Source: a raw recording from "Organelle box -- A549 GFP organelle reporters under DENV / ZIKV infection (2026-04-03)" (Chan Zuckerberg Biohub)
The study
Live human lung adenocarcinoma A549 cells, each well carrying one GFP-tagged organelle marker, were imaged in 3D every 6 h on a spinning-disk confocal in two uninfected wells, one Dengue-infected well and one Zika-infected well per marker. The collection allows organelles to be compared across these conditions.

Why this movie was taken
It is one of 17 uninfected control fields for this marker (wells A6 and B6), here from well B6; no virus was added. Two grey panels show the same field. Left: GFP-tagged MAP1LC3B, a marker for autophagosomes, as a maximum projection that may not span the whole cell depth (gamma 0.7; brightest parts can saturate). Right: label-free phase, one plane. There are only 4 frames, at 0, 6, 12 and 18 h after the first; 0.352 µm per pixel. Filming began a few hours after virus was added to the infected wells. Contrast is fixed, with no correction for bleaching, drift or focus. Cells can move, divide or detach unseen between frames. Fields of one well may overlap. No nuclear, membrane or infection channel is shown.

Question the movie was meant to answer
What do the distribution and brightness of the MAP1LC3B signal, and the cells' shape and number, look like over 18 h without virus, as a baseline for the infected wells?

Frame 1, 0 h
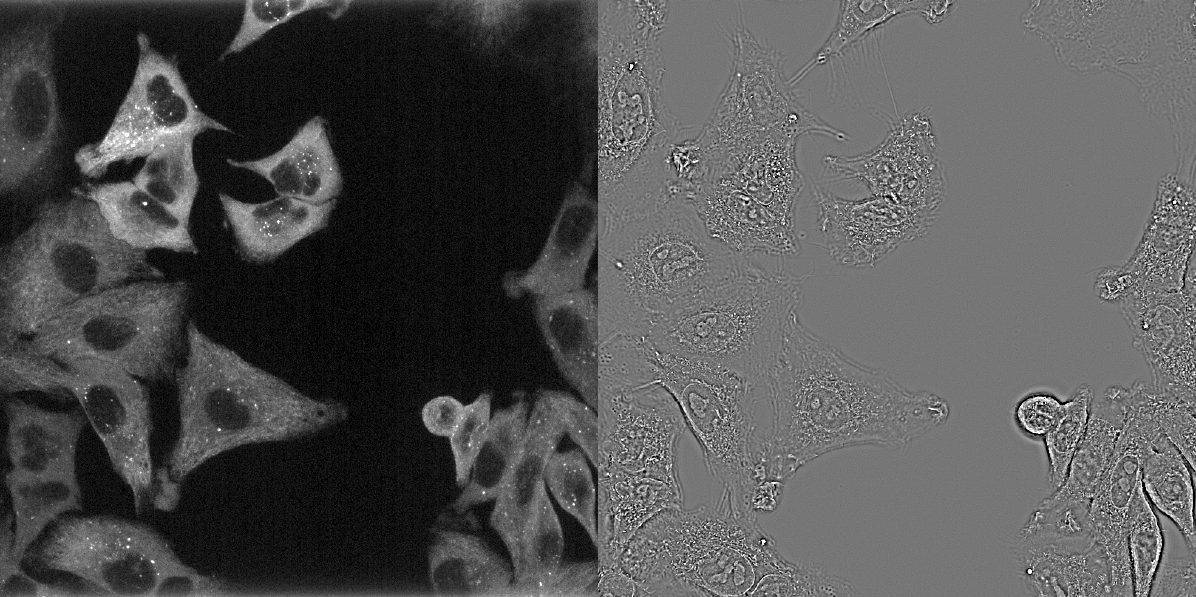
These A549 lung carcinoma cells carry GFP-tagged MAP1LC3B, a ubiquitin-like protein that normally shuttles between a soluble cytosolic pool and a membrane-bound pool. From other work, the ATG7/ATG3 and ATG5–ATG12–ATG16L1 machinery attaches it to phosphatidylethanolamine on growing autophagosomes. Fusion with lysosomes then degrades the inner-membrane copies and quenches GFP with acid, so puncta report mainly autophagosomes not yet acidified, and their number reflects formation balanced against clearance. Flaviviruses such as Dengue and Zika remodel membranes and engage autophagy; this virus-free field shows how much the marker and cells vary on their own.

At the start, most cells are in a low, basal state: LC3B is largely diffuse in the cytoplasm and weaker in the nuclei, with few puncta. A handful hold more, notably the bright upper-left cell, with clusters beside its nucleus and toward one end, and the neighbouring pair, with puncta near or over their nuclei. Diffuse brightness differs severalfold between cells, probably through expression level and cell thickness, so brightness alone does not measure autophagy. The cells are spread and subconfluent, leaving a wide open area to migrate into, and several extend tapered processes. One rounded cell at the right-hand group could be entering mitosis or detaching.

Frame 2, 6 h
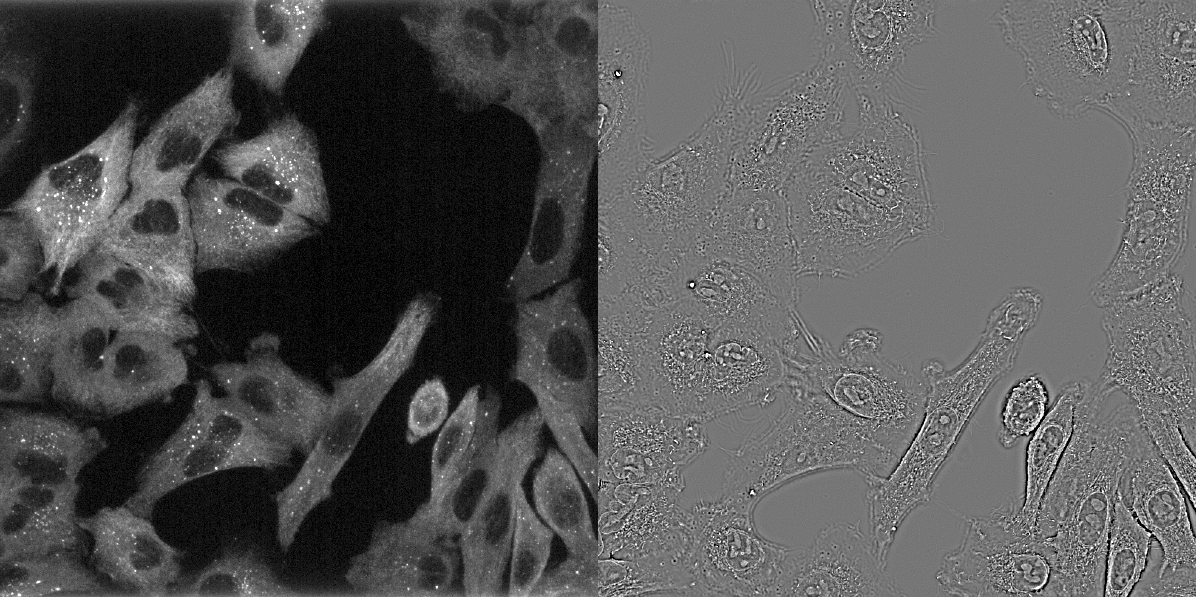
Over these six hours the cells keep basal autophagy running while they move into the open space, and their brightest LC3B puncta become more numerous. The cell-free area falls from more than a third of the field to about a quarter, and nuclei in view rise from about 25 to about 32, through immigration, division or both. Area per nucleus hardly changes, so added cells, more than general spreading, fill the space. The brightest puncta go from roughly three to five per cell while fainter ones only keep pace with cell area, so autophagosomes may be larger or richer in LC3B, though flatter cells would also sharpen them.

The facing pair has spread and filled in its concave side, and each cell holds a cluster of puncta beside its nucleus, while two bright neighbours, probably the same ones as at 0 h, have almost none. Puncta load therefore differs between cells even at similar diffuse brightness. Juxtanuclear clustering fits what is known elsewhere: dynein carries autophagosomes toward the perinuclear region (PMC4906411). Individual vesicles probably turned over between frames, so a persistent cluster suggests sustained formation and clearance.

One lower cell is now long and narrow, with a blunt, ruffled end in the open space, consistent with migration. Near the right-hand group, a compact oval cell, probably the earlier rounded one, remains poorly spread; with no clear daughter pair, division there is unsupported.

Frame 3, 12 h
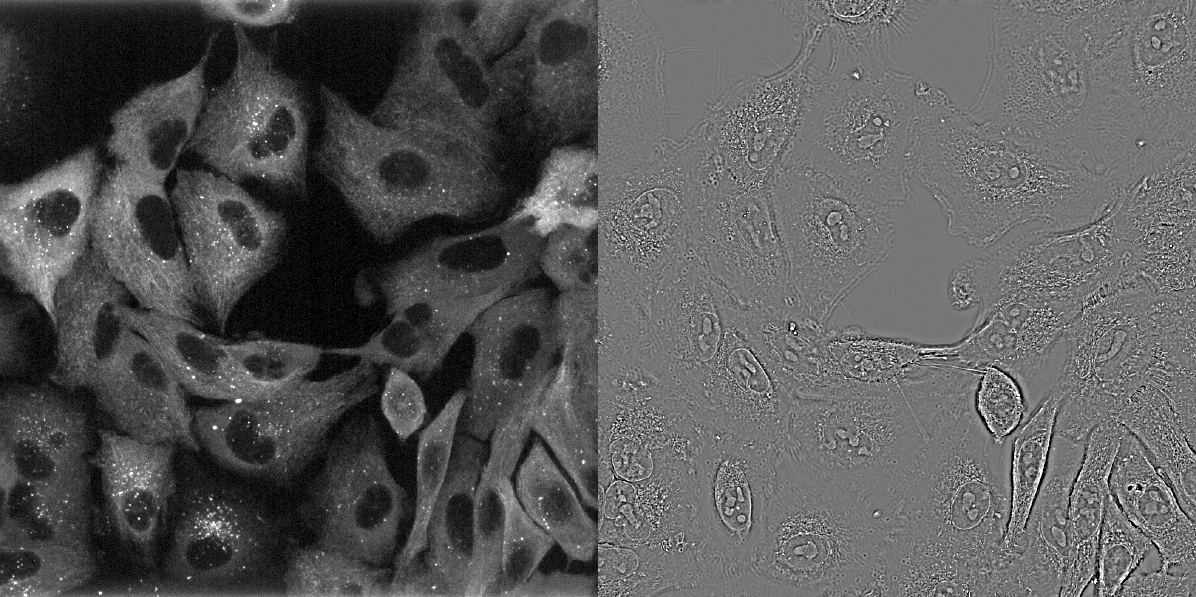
The A549 sheet is closing its open space: cells from both sides have moved in and spread, leaving only a small remnant. Migration probably dominates, though division between frames could contribute. The long narrow cell can no longer be identified; it may have spread or moved. Two cells now touch through a thin cytoplasmic strand, either a contact made by processes or a late division bridge, which one frame cannot separate.

Autophagosome load stays uneven. One lower cell holds a dense juxtanuclear cluster of LC3B puncta, and a few others moderate clusters, while most gap-filling cells carry only scattered ones. High load thus arises without virus, from more formation or slower clearance. Fine striations in the diffuse LC3B may reflect microtubule association, known from other work.

The compact oval cell, probably the same one, remains attached, now tapered and with puncta, which argues against my earlier mitosis or detachment suggestion. At the top edge, a partly cropped cell has rounded amid retraction fibres, possibly entering mitosis.

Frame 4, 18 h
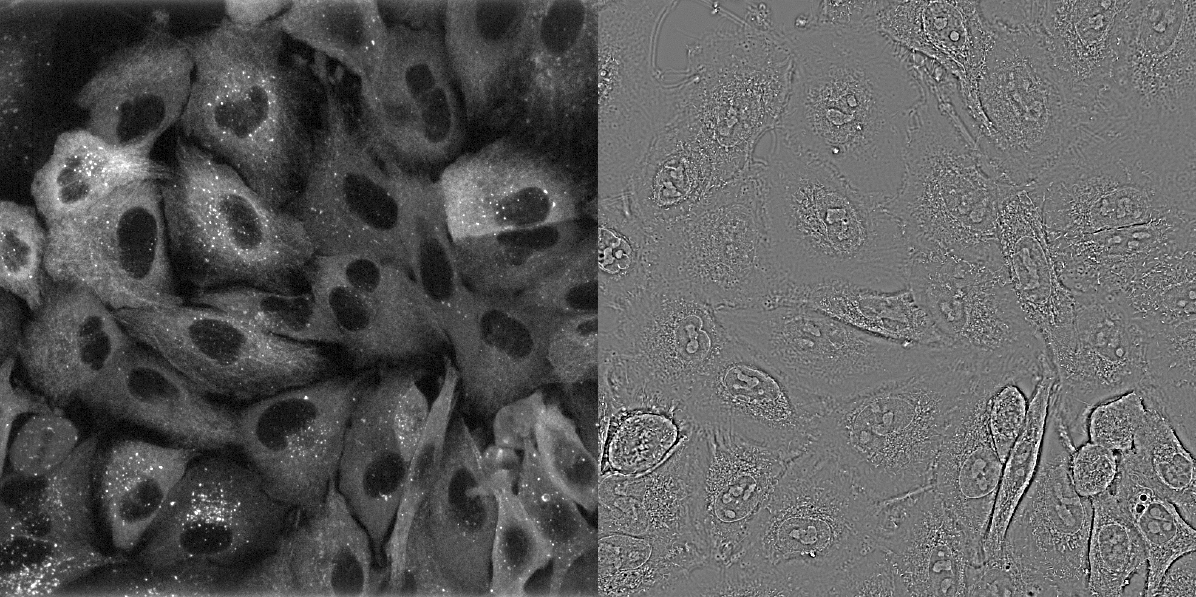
The A549 cells have closed the gap into a nearly continuous sheet, and autophagosome load stays uneven. Nuclei in view rise from about 35 to about 42, but area per nucleus stays near 1,100 µm², so the sheet becomes continuous without packing more tightly on average. Cells from both sides now meet along broad borders where the thin strand was, so its nature stays unresolved. The cell beside it still has two adjacent nuclei, as at 12 h, and is probably binucleate.

Across the field the density of bright LC3B puncta rises only about a tenth. Of two cells I can follow at the former gap's left margin, one has nearly doubled its bright puncta in a denser juxtanuclear cluster, while the other has about as many, now arranged around its lobed nucleus. The heavily loaded lower cell keeps its cluster. Local changes could mean more formation or slower clearance, but thicker cells or focus could contribute.

At the left edge a cell has rounded up, and LC3B fills its interior without the usual dark nucleus, apart from a faint central band. It is probably in mitosis, with the nuclear envelope broken down, though a thick cell seen in projection could look similar. Nearby, two bright cells stand near where one was; the fully visible one has a smaller nucleus, so division is plausible, but immigration could explain them. Compact cells have appeared at lower right, without clear daughter pairs.

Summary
LC3B shifts between a soluble cytosolic pool and a lipid-bound pool on autophagosomes; lysosomes then degrade it and quench GFP. Puncta therefore reflect the balance of formation and clearance, not flux. At 0 h, the A549 cells were subconfluent, with more than a third of the field open, mostly diffuse LC3B outside the nuclei and few puncta in most cells. By 6 h, they had begun filling the gap, several held juxtanuclear puncta, consistent with dynein-driven transport, and the brightest puncta had risen from roughly three to five per cell. By 12 h, less than a tenth of the field was open, and one lower cell carried a dense cluster. By 18 h, the cells formed a nearly continuous sheet; some had gained bright puncta while others stayed sparse, and one cell had rounded up, probably in mitosis. Nuclei in view rose from about 25 to about 42 while area per nucleus stayed near 1,100 µm², so added cells, by immigration, division or both, filled the space more than net spreading did. No division was followed to two daughters.

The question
The movie answers this partly. Without virus, LC3B is mainly diffuse and cytoplasmic, its brightness differs severalfold between cells, and puncta range from few to dense juxtanuclear clusters (all frames). Total puncta climb to 18 h, but after 6 h mostly because more cells occupy the field: bright puncta per cell then change little. Counted with one fixed contrast cut-off, three other uninfected fields show no shared trend in bright puncta per cell area: one rose, one stayed about level and one fell. An increase in infected wells would need comparison at matched time and cell number. Cells change from spread, tapered shapes around open space (0 h) to a nearly continuous sheet with some compact cells (18 h). One field cannot set the normal range, separate division from immigration, or measure flux. Bleaching, focus and incomplete depth limit brightness comparisons.

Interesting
First, neighbouring cells in the same medium differ strongly in puncta load, and the loaded lower cell keeps its cluster from 12 to 18 h. This could mean lasting differences in lysosomal clearance, cell-cycle stage or reporter expression. The difference is clear, its cause unknown. Bafilomycin A1 with a tandem mCherry-GFP-LC3B reporter would separate formation from clearance.

Second, diffuse LC3B in most cells is two to four times dimmer over the nucleus than in cytoplasm; the exceptions are compact or rounded, where thickness or mitosis could fill in the nucleus. In COS-7 and HeLa cells, soluble EGFP-LC3 was instead enriched in the nucleus, it stayed enriched when autophagy was induced, and blocking CRM1 export with leptomycin B in COS-7 cells did not change it (PMC2843706). These A549 cells may retain LC3B in the cytoplasm, perhaps in complexes or on microtubules. I am confident of the contrast, less of its meaning. Endogenous LC3B staining and photobleaching recovery across the nuclear envelope would test it.

Third, several cells have lobed or paired nuclei, including one beside the former strand at 12 and 18 h. Failed cytokinesis could produce binucleate cells, but overlap could mimic them; confidence is moderate. Nuclear and membrane labels imaged every 10 minutes would decide, and show whether such cells carry more autophagosomes.

